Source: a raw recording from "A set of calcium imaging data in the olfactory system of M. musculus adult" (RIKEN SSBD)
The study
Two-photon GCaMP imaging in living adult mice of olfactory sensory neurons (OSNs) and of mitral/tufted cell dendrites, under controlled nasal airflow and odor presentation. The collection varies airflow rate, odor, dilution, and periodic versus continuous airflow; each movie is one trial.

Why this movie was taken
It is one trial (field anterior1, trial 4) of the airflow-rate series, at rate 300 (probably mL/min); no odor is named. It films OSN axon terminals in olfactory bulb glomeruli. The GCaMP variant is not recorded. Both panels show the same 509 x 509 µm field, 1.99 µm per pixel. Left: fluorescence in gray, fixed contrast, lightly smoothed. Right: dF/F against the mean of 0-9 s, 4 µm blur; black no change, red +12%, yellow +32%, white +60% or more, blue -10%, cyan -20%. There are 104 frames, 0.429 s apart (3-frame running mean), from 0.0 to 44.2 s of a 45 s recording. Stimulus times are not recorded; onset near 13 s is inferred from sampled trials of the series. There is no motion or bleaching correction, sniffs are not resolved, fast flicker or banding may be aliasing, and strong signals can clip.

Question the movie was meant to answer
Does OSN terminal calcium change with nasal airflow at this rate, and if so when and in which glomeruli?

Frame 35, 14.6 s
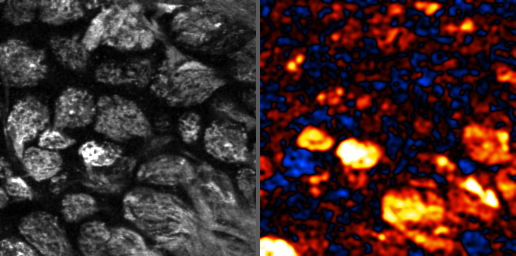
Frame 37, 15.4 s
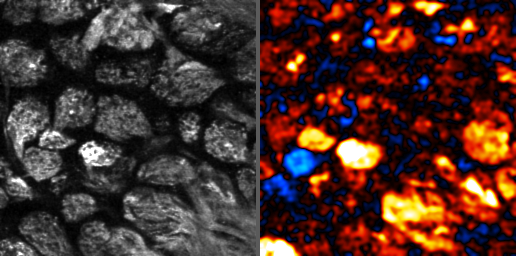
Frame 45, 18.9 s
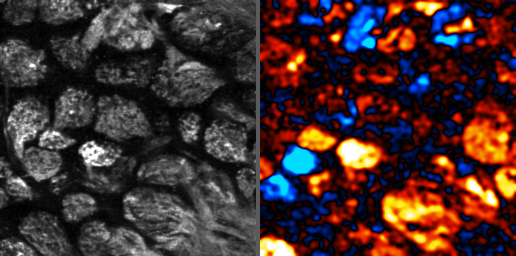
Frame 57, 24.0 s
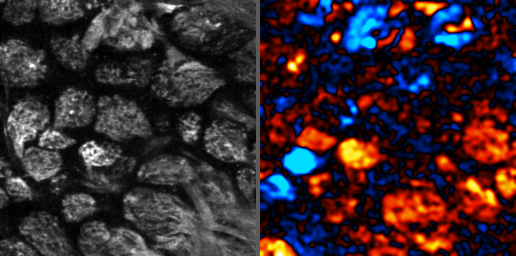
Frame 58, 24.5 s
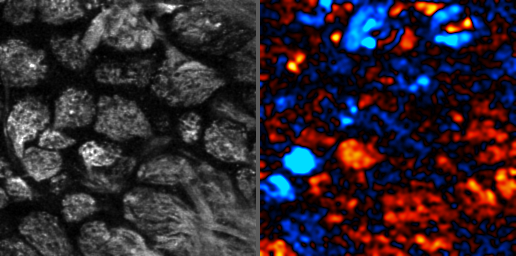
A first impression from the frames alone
Island-shaped suppression of OSN terminals during the probable airflow, in a field with no named odor. Seen: whole islands fall below baseline (the deepest beyond -20%) while close neighbours rise, and the falls stop at island borders. Established: calcium can fall this far only if resting calcium or resting fluorescence is substantial, and OSN terminals can be inhibited presynaptically through GABA-B and D2 receptors. Inference: moving air may remove a tonic ambient-odor or mechanical drive, or active circuits may inhibit these terminals. The background asks only whether calcium changes, so a receptor-specific negative airflow response in presynaptic terminals deserves a close look.

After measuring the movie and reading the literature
Two nerve-terminal glomeruli dim slowly during probable airflow
In one mouse, while air was probably flowing through the nose, 2 of 37 measured patches of smell-nerve endings slowly lost part of their calcium-indicator glow as others brightened, and the same two dimmed again in the one other trial; the cause is untested.

The missing tests limit everything below: there is no calcium-independent marker, no trial without air or with filtered air, no image of the matching somata, and no depth stack. What is seen is a loss of fluorescence; lower calcium is inferred and its cause is untested.

During the inferred airflow, 2 of 37 segmented patches of OSN terminals fell by more than 10% in both of two trials of one field in one mouse; 9 of 37 rose by more than 10% in both. Windows without stimulus never went below -6.2%. S1 falls about 37% here and 26% in the rate-200 trial, S2 about 23% and 14%. The exact size depends on an unknown display floor, but the separate dF/F panel also shows S1 at its cyan end in both trials. The third place listed by the first reader, the left lobe of the upper glomerulus, did not repeat, and lasting spots lie nearby.

S1 meets an excited neighbour across about 12 um with opposite sign. Its interior keeps its texture as well as three steady neighbours do, and lateral shift is negligible. These facts argue against motion. Against this reading, the whole-disk texture correlation was lower (0.91), pointing to a rim effect; the residual in S2 partly follows the plane difference; 12% of inner S2 pixels are clipped at baseline; and S1 had not fully recovered at the end. S1 is thus firmer than S2.

The suppression is slow. Three excited glomeruli reach half plateau at 13.7-14.2 s and half decay at 24.0-24.5 s; S1 and S2 need until 15.0-15.4 s and 27.5-27.9 s. The 3-frame average cannot produce these lags. Since signals in the same field can fall faster, indicator lag alone is unlikely, although its kinetics may differ at low calcium. Slow washout of a resident odor, slow receptor adaptation or presynaptic inhibition would all fit. I lean to reduced drive from the nose because most patches are spared, but weakly.

The nearest paper I opened, PMC6768483, already reports mild suppression of dorsal OSN input by pressure change. What is left as new is a slow fall in identified single glomeruli beside excited ones. An older paper considered inhibited glomeruli postsynaptic (PMC3578271), and basal glomerular activity is known to depend on airflow (PMC13116878). The probable source, Iwata 2017, could not be read and may show this.

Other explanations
1. Presynaptic inhibition by bulb circuits (GABA-B/D2, short axon cells), about 25%. For: seconds-long kinetics, excited neighbours; short axon cells contact OSN terminals (review, PMC12443305). Against: 35 of 37 patches lack a repeated fall, so it would have to be selective. Needs antagonists; untested.

2. Odor in the air line acting as receptor antagonist or inverse agonist (within the 60% peripheral share). For: odor antagonism in OSN somata and terminals (PMC7335155). Air composition unknown; untested.

3. Axial motion, about 8% for S1 and 15% for S2. Against: inner texture kept, most neighbours steady, no lateral shift, residual unlike plane difference in S1. For: S2 residual, rim decorrelation in S1, changes at the top of the field. The plane test is indirect because the depth difference is unknown.

4. Blood absorption or pH effect on GCaMP, about 5-7%. Against: sharp border. The dark ring around S1 rose 8%, but this ring may include light from excited N1. A glomerulus-specific pH change is not excluded.

5. Bleaching alone, under 1%: most of the signal returns. Slight bleaching could add to the incomplete recovery.

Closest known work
Nearest opened: PMC6768483. Same: calcium imaging of OSN input (OMP-GCaMP6f) in mouse with clean-air flow and vacuum; its Fig 6 caption says the dorsal bulb 'only shows mild response suppression' to pressure change, and the text reports negative lateral-bulb responses to vacuum off. Differs: widefield and averaged over glomeruli. Left as new: identified single glomeruli falling slowly, in the same field as excited ones, in both of two trials.

PMC3578271 (opened): odor-inhibited glomeruli in the neuropil, thought postsynaptic because such responses had never been observed in receptor axon terminals. Differs: odors, different dye and cells.

PMC13116878 (opened): basal glomerular calcium depends on OSN firing and nasal airflow, and slightly on ambient odor. Differs: nostril plugging, slow ratio maps, not OSN terminals only.

PMC7335155 (opened): odor antagonism in OSN terminals and somata; cites Inagaki et al. 2020 on widespread inhibition in OSNs in vivo, of which only the title was seen.

PMC6597857 (opened): clean-air inhalation suppresses some tufted and mitral cells; postsynaptic.

PMC12443305 (opened): review of short axon cell inhibition of OSN terminals.

PMC4826873 (abstract only): odorants inhibit mammalian receptor neurons through PI3K.

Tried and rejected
Lateral drift, duplicate frames; noise, by random disks and no-stimulus windows; common drift of roughly 4-7% before the stimulus, divided out; contrast floor, which reduces the fall but does not remove it; axial shift by the other movie's plane (indirect). The movie is a single-plane excerpt, not a projection, and the 3-frame mean spreads a step by only about 0.43 s; it cannot make the 1.2-1.7 s onset lag of S1 against the excited glomerulus A2 or the 3 s recovery lag. The first reader's upper lobe was dropped. A larger fall at the higher rate is one trial each and is not claimed as rate dependence. PMC7443284 could not be opened; PMC9352350 was opened and gave nothing on falls below baseline.

